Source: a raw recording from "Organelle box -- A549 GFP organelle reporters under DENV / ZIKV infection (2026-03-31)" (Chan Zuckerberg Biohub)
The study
Live A549 human lung adenocarcinoma cells, each well carrying one GFP-tagged organelle marker, were filmed in 3D every 6 h on a spinning-disk confocal under Dengue virus, Zika virus or uninfected conditions (two uninfected wells). The collection allows organelles and cell shape to be compared across conditions.

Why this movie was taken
It is one of nine Dengue-condition fields with this marker, all from well C5; fields may overlap and are not independent replicates. It was not chosen for what it shows and may be uneventful. Left: GFP-tagged CLTA, marking clathrin-coated vesicles, as a maximum projection that may not span the cells' whole depth (gamma 0.7, fixed contrast, brightest parts can saturate). Right: label-free phase, one plane, reconstructed from brightfield. Scale 0.352 µm per pixel. There are only 4 frames, at 0, 6, 12 and 18 h after the first; filming began a few hours after virus was added, exact delay and dose not given. No channel reports which cells are infected. Cells can move, divide or detach unseen between frames. Bleaching, drift and focus are not corrected.

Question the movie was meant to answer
In a well given Dengue virus, do the CLTA signal and the cells' number, shape and phase appearance change over 18 h, and does any change differ from that in uninfected or Zika wells?

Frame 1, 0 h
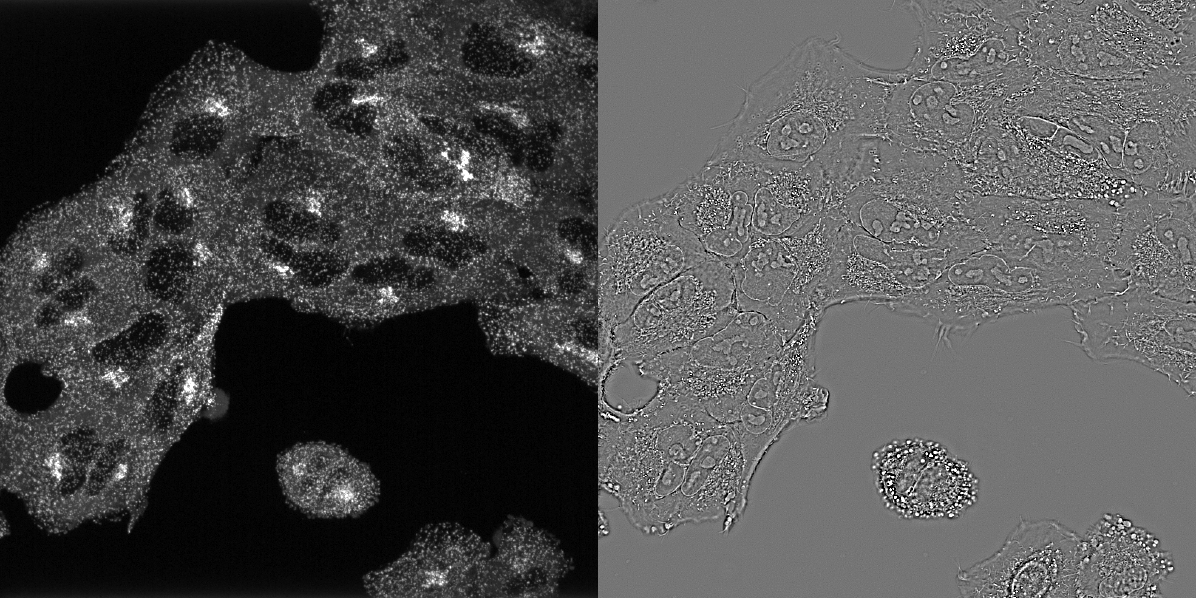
These A549 cells carry GFP on clathrin light chain A, a subunit of the three-legged triskelions that assemble into cages around budding vesicles. In cells generally, clathrin gathers receptors into pits at the plasma membrane and also sorts cargo at the trans-Golgi network and endosomes, while unassembled triskelions wait in the cytosol. Dengue virus is known to enter many cell types through clathrin-coated pits, although in A549 blocking that route has even raised the yield of one Dengue-3 strain (PMC4607419); it then replicates on ER membranes. The experiment asks whether this trafficking system, or the cells' health, shifts as infection proceeds. Entry may largely be over already, since filming began hours after virus was added.

At this point the machinery looks intact. Nearly every cell carries hundreds of scattered CLTA puncta, probably mostly coated pits and vesicles, over a dimmer cytosolic haze that the nuclei exclude. Most also hold a bright cluster beside the nucleus, probably trans-Golgi and nearby endosomal coats. Puncta lying over nuclei fit coats on the cell surface above or below, flattened together by the projection.

The cells form a cohesive, spread epithelial sheet with free edges and one round gap inside it, and phase shows clear nuclei with prominent nucleoli. Beside the sheet sits a compact island about 39 by 28 µm, rimmed with refractile beads. Phase shows a straight seam across its middle and each half has its own CLTA cluster, so it is probably two tightly apposed cells, perhaps recent daughters. A cell in the next small island is bead-rimmed too; nothing here ties this to infection.

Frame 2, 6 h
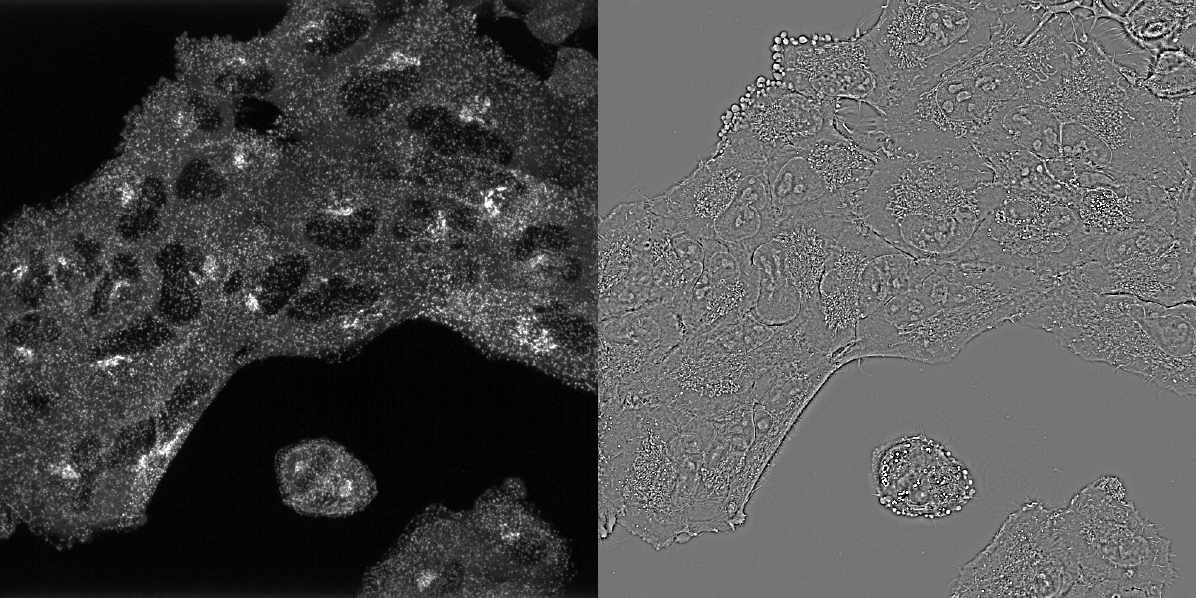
The epithelial sheet is remodelling by migration while its clathrin system stays much the same. Cells have shifted so far that many can't be matched one to one. The ragged inner margin, which carried a bleb-bearing cell, is now a smooth concave arc, as expected if edge cells pull on a shared contractile actin cable, although actin is not labelled. The outer notch and the round CLTA-free gap inside the sheet have closed, but a smaller gap about 14 µm across has opened just behind the outer margin, crossed in phase by fine strands like retraction fibres. Cells are thus pulling apart in one place while sealing in another.

CLTA puncta remain dense and most cells keep a juxtanuclear cluster, so there is no obvious loss or dispersal of coats.

Beaded refractile blebs now line one outer margin next to the new gap. At the sheet's far corner, raised, rounded cells with faint, diffuse CLTA face the sheet across a clear gap spanned by thin strands, which suggests they have retracted; stress, detachment or division could explain that. The isolated island is still compact and bead-rimmed, with a separate CLTA cluster in each half, as expected of a stable pair of cells. Without an infection marker, none of this can be assigned to Dengue.

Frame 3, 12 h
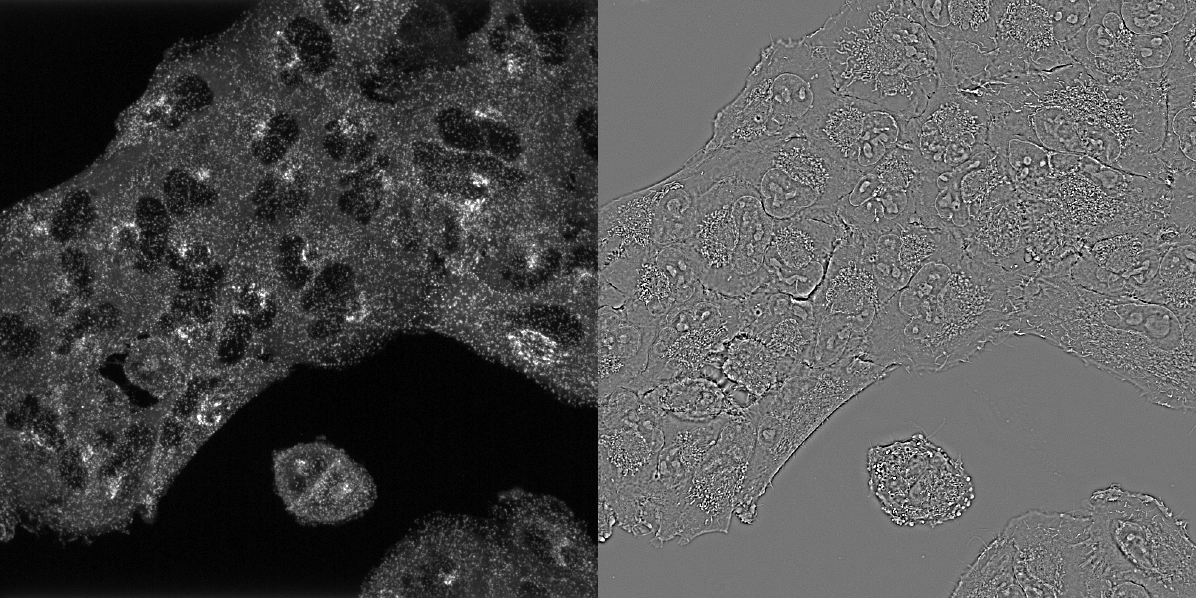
The sheet is growing and resealing rather than deteriorating: CLTA-bearing cells now cover about 73% of the field, up from 69% at 6 h. The small gap behind the outer margin has closed and the beaded blebs there are gone. Flat cells with clear nuclei fill the corner where raised cells sat. Several carry only weak CLTA, so they may be the same cells respread or dim expressers that moved in; such dim cells also occur in uninfected wells. Nuclei are more closely packed in the sheet's middle, which could reflect division, crowding or both, and several are notched or bean-shaped around a granular organelle mass.

Inside the sheet, two raised cells have pulled away from their neighbours and flank a crescent-shaped gap about 20 µm long: one rounded, one lens-shaped. The rounded cell keeps CLTA puncta and a faint central patch but shows no clear nuclear void, and phase shows it packed with granules. Mitotic rounding, a pair of new daughters, or dying and extruding cells could all look like this.

The isolated island now shows a straight CLTA-bright seam between its two halves, each with its own cluster, which supports two apposed cells rather than one.

Elsewhere puncta are as dense as before, while juxtanuclear clusters stand out less from the haze. In one cell on the inner margin the cluster has opened into a nearly complete ring about 18 by 13 µm beside the nucleus; it was a compact patch at 6 h. Clathrin trafficking shows no clear Dengue-linked collapse.

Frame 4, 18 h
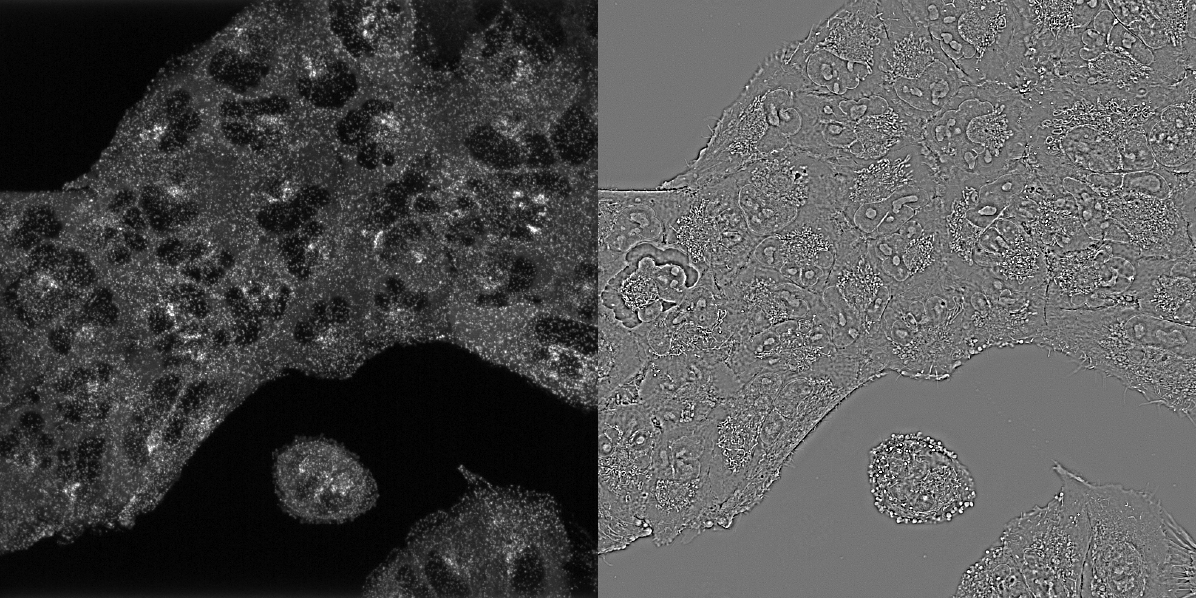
The sheet has healed its internal gap and kept its clathrin system running. Flat cells now occupy the site of the crescent, so the raised cells there respread, divided or left; six-hour sampling cannot say which. Nearby, phase shows lobed, smooth pockets with refractile borders wrapping around one cell's nucleus and granular organelle mass. CLTA continues through them, so they are not holes in the sheet; fluid-filled vacuoles or clefts between overlapping cells would fit.

The isolated island still has a bead-rimmed outline and CLTA clusters in both halves. Its seam is no longer distinct, probably because the contact tilted or left focus, so it is still best read as an unspread pair.

Most CLTA-excluding nuclear areas now look lobed, bean-shaped or split, more than at 12 h. In phase many of these nuclei curve around a round granular mass that also holds the CLTA cluster. In another cell line, Zika's ER-derived assembly compartment bends the nucleus into a bean shape in this way (PMC8699624), and Dengue also gathers ER beside the nucleus (PMC10754076), so infection is a plausible cause here. Crowding, overlap or multilobed nuclei remain possible, and nothing marks virus.

Puncta are as dense as at the start, but juxtanuclear clusters are weaker against a steadier haze. The inner-margin cell keeps its ring, now dimmer. This field shows no clathrin collapse or widespread death, but without infection markers it cannot by itself reveal Dengue's effect.

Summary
Clathrin triskelions, reported here by CLTA, assemble into coats that in cells generally take cargo in at the plasma membrane and sort it at the trans-Golgi and endosomes. At 0 h nearly every cell in the sheet held dense puncta, probably coated pits and vesicles, and most had a bright juxtanuclear cluster, probably trans-Golgi and endosomal coats. Puncta density stayed constant for 18 h at about 16 detected spots per 100 µm², while clusters became steadily weaker against the haze and often more broken up.

The sheet remodelled more than its coats did. It spread from about 62% to 73% of the field, closing its gaps. At 6 h the inner margin had become a smooth arc, while blebs and a new gap marked the outer margin and raised cells stood at one corner; by 12 h these areas were flat and sealed. Two raised cells beside a gap at 12 h were no longer recognisable at 18 h, when the gap had closed. Nuclei became more crowded and their voids more lobed. A compact, bead-rimmed island, probably two apposed cells from the start, never spread.

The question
The movie answers this partly. Punctate CLTA does not change, and there is no coat loss or widespread death. Clusters lose about a third of their contrast. The haze falls only about 8%, so bleaching alone is an unlikely explanation, but focus and cell turnover remain possible. Shape and phase appearance do change: margins and blebs between 0 and 12 h, crowding and lobed nuclei at 12 and 18 h. Cell number can't be compared reliably because cells cross the field's borders.

A limited comparison is possible with three uninfected fields, one Zika field and a second Dengue field. Cluster dimming, blebs, rounded cells and gap closure also occur without virus, so none is specific. Two differences are suggestive. Clusters lost 27–33% of their contrast in the Dengue and Zika fields against 8–23% in the uninfected ones. At 18 h about 65–75% of nuclear voids were lobed or indented in the Dengue and Zika fields against about 25–50% in uninfected ones, though the size of this gap depends on how voids are outlined and individual fields can overlap. The two Dengue fields also gained less ground than the others. With one well per virus, fields that are not independent and no infection marker, this cannot establish a Dengue effect, and Dengue did not separate clearly from Zika.

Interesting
1. Nuclear voids become lobed or bean-shaped, clearest at 18 h, often around a granular mass holding the CLTA cluster. An ER-derived viral compartment could indent them, as Zika's does in another cell line (PMC8699624); crowding, overlap or faulty mitosis could too. I am fairly sure of the pattern, moderately of its excess in virus wells, and not of its cause. A DNA dye, lamin, an ER marker and NS3 or dsRNA staining across all wells would test the link.

2. A cell on the inner margin turns its CLTA cluster from a patch at 6 h into a ring about 18 by 13 µm at 12 h, still present but dimmer at 18 h. Its fixed place at the edge makes it very probably the same cell. The ring could be Golgi spread around a viral or other perinuclear compartment, a Golgi ring seen end-on, or coats around an endosome group; which one is a guess. TGN46, EEA1 and dsRNA co-labelling in 3D would separate these.

3. The isolated island stays compact and bead-rimmed. A seam in phase at 0 h and in CLTA at 12 h, with two CLTA clusters throughout, suggests an apposed pair that spreads poorly; a binucleate cell is less likely. Why it does not spread is unknown. Imaging every 10 minutes with membrane, DNA and viability dyes would decide.

